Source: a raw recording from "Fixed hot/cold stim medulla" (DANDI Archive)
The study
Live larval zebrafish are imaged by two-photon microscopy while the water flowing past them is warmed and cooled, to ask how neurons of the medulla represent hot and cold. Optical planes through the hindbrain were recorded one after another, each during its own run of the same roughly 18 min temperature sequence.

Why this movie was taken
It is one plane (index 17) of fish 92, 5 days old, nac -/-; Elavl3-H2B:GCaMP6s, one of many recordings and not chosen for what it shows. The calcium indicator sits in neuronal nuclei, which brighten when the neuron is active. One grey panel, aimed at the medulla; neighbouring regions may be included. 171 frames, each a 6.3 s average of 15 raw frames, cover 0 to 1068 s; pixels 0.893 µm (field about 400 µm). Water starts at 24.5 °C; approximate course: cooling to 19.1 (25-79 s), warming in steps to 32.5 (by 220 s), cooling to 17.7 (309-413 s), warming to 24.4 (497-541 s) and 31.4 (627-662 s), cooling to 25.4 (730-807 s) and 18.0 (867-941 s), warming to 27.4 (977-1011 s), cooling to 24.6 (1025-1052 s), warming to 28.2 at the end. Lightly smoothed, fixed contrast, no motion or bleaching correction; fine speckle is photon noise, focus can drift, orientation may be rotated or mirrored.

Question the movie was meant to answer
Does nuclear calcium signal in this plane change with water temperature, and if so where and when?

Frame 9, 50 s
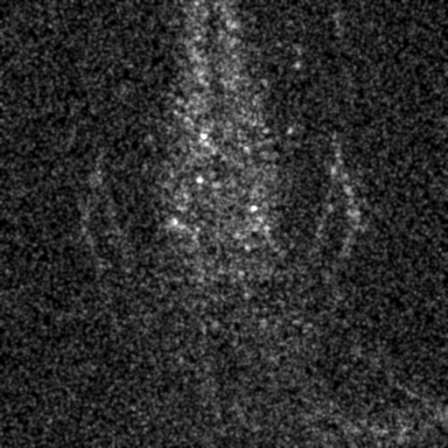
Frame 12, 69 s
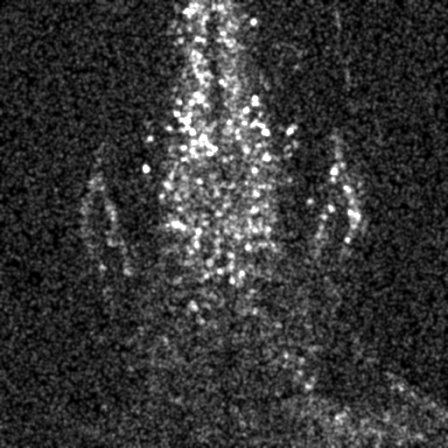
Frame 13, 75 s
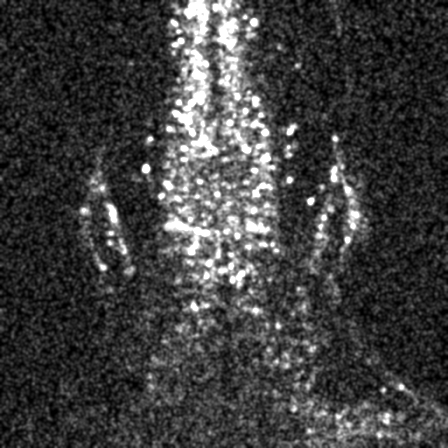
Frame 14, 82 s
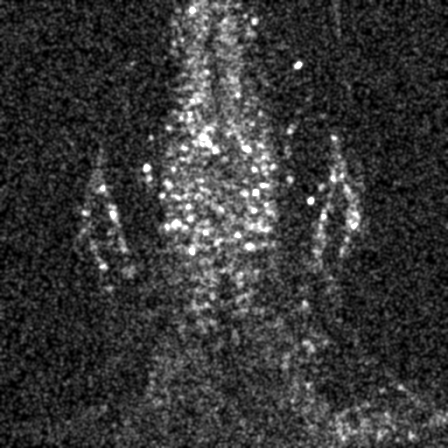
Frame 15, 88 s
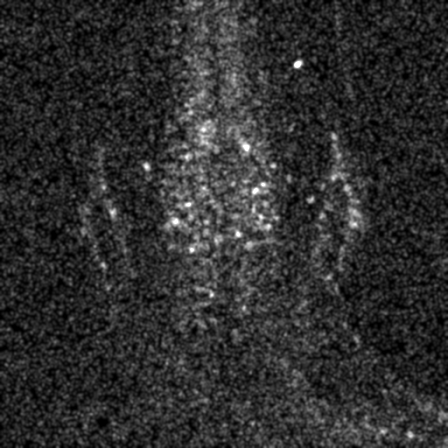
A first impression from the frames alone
Abrupt bilateral population surge during a smooth cooling ramp, reversing at a similar temperature on rewarming. Seen: the columns change little until 44-50 s, a few nuclei brighten by 57 s, and dozens on both sides light up at 69-75 s (about 20-19 °C). Most fade by 94 s (about 22.5 °C). The outlines stay put and slide only about 3 µm. Established: the water cools at a steady rate, and the nuclear sensor decays over several seconds. Inference: the steep recruitment suggests a cold threshold amplified by recurrent circuits, or a cold-evoked swim or struggle. Similar signal at similar temperature in both directions argues against a pure response to cooling rate. The notes report the surge in other planes and in later deep coolings, so a chance burst is unlikely, but sensing and motor drive are not separated.

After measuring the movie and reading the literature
Cold water switches on many fish hindbrain neurons
When the water around a young zebrafish cools to about 20 °C, many hindbrain neurons on both sides light up within about 15 seconds and fade on rewarming; a cold response of this kind returned at all 15 deep coolings in five other recordings from three fish, but whether it reflects sensing, movement or both was not tested.

Three limits come first. No movie has a tail record, so sensing and movement cannot be separated. Depth was not measured. And this plane loses the tissue before the second deep cooling.

The event itself is real. Of 418 peaks chosen in the first minutes, 8% are active at 63 s, 44% at 69 s, 73% at 75 s and none at 94 s. Both sides rise equally. Choosing peaks on a maximum projection inflates these shares, but the raw mean of whole columns also more than doubles. Averaging over 6.3 s can make staggered onsets look simultaneous and would hide swim bouts; it cannot create the rise. Thermal drift is genuine, yet the big step comes with almost no lateral shift.

The cold response repeats at 15 of 15 deep coolings in five other movies from three fish. The ten later coolings are a fair test, because cells were picked on the first: 49-95% of chosen cells respond again, against 3-48% of the rest. In one plane the rest respond widely too. Recruitment as steep as in this movie is seen clearly in only one other plane.

Ten of ten shallow coolings leave these cells almost silent, so cooling rate alone is not the trigger. Nor does cold level alone fit well: during the long 18 °C hold the response fell in five of five movies. Against this, after the third cooling the decline was clear in one of five, slight in two, absent in one and reversed in one. Level plus cold-gated cooling gives the best fit, by a small margin in some movies. Apparent dependence on earlier warmth may come from the approximate temperature course. Individual cells show no stable onset temperature.

I favour a mainly sensory cold response. Brief bursts in warm water recruit different cells from the cold response, which argues weakly against swimming as the whole cause; whether those bursts are swims is unknown. The dip and jump before the peak in this movie would suit a struggle added on top. Recurrent amplification is untested.

The nearest opened paper, PMC8996001, reports a reversible hindbrain calcium surge when similar larvae are cooled to 11 °C, and suggests pump failure. PMC10310322 already describes cold-excited hindbrain neurons. What remains is modest: the surge appears at about 20 °C, returns in the same cells over three coolings, and can subside while the water stays cold. No paper from this dataset was found, though one probably covers it.

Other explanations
1. Cold-driven swim or struggle: sole or main cause about 20%, some contribution quite likely. For: no tail record, the 6.3 s averages hide bouts, and main shows a dip and then a jump, as a discrete event would. Against: the three strongest warm-water burst frames in each of 5 movies (15 frames, several from the same event) recruit other cells (correlation with the cold pattern -0.36 to 0.17). That those bursts are motor is a guess, and in fish 91 some may be plane changes.
2. Calcium rise by slowed pumps or spreading depolarisation, as proposed at 11 °C in PMC8996001: about 10%. Against: milder cold, reversal within about 20 s in main, decline while still cold in cooling 2. For: the wide response in plane 13 and the poor decline in the hold after cooling 3.
3. Focus or sensor brightness as main cause: about 5%. For: y drift follows temperature (r 0.55-0.96 in all 6 movies), fish 91 visibly changes plane, depth was not measured. Against: no lateral shift at the step; the signal falls with steady position in cooling 2.
4. Chance burst: below 1% (15 of 15 coolings).
5. Elapsed time: rejected, coolings at three different times respond. Cooling rate alone: rejected by 10 of 10 shallow coolings.

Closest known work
PMC8996001 (opened), nearest: 5-7 dpf elavl3:nls-GCaMP6s larvae, two-photon; cooling to 11 °C gives a calcium surge in hindbrain and pretectum, starting about 30 s after cooling begins, earlier in hindbrain, linked to temperature, dropping within 2 min after the cold ends. Same: nuclear sensor, hindbrain, widespread reversible surge on cooling. Differs: 11 °C, read as pump failure or spreading depolarisation, stays raised in cold; here about 18-20 °C, repeatable, and falling during the cooling-2 hold.
PMC10310322 (opened, passages): a neuron type excited by colder temperatures found mostly in hind- and midbrain, plus nonlinear and mixed stimulus-motor cells. Same: cold-excited hindbrain neurons. Differs: the passages read do not describe a steep recruitment near 20 °C.
PMC12151342 (opened): heat and motor mixing, behaviour at 25-28 °C, no cold imaging found.
PMC5025543 (opened): 18 °C water as a stressor, behaviour only.
Not read: Haesemeyer 2018 (PMC5985529, not in the open collection); Palieri 2024 (the id tried led elsewhere).
Left as new: only the milder temperature, the cell-level repeat over three coolings and the dependence on level plus cooling.

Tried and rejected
Rejected: pure cooling-rate code; chance burst; elapsed time; duplicated frames. Made unlikely, not excluded: focus change (depth not measured). Weakened: a fixed temperature threshold (signal falls at 18 °C in the cooling-2 hold, 5 of 5, but not clearly after cooling 3). Not established: history dependence. At 22 °C signal was 2.8-4.1 in cooling 2 against 0.9-1.6 in cooling 1, 5 of 5, but cooling 3 resembled cooling 1, ramp 2 is longer, and a curved true ramp would give the same bias. Stable per-cell thresholds: not supported (r 0.03-0.42). The reader's symmetry argument is weak: the sensor decays slowly, and at about 22 °C left-column brightness was 225 on cooling but 180 on warming. Tests that could not be run: tail or fictive-swim record, varied cooling rate, depth registration, later coolings in this plane.

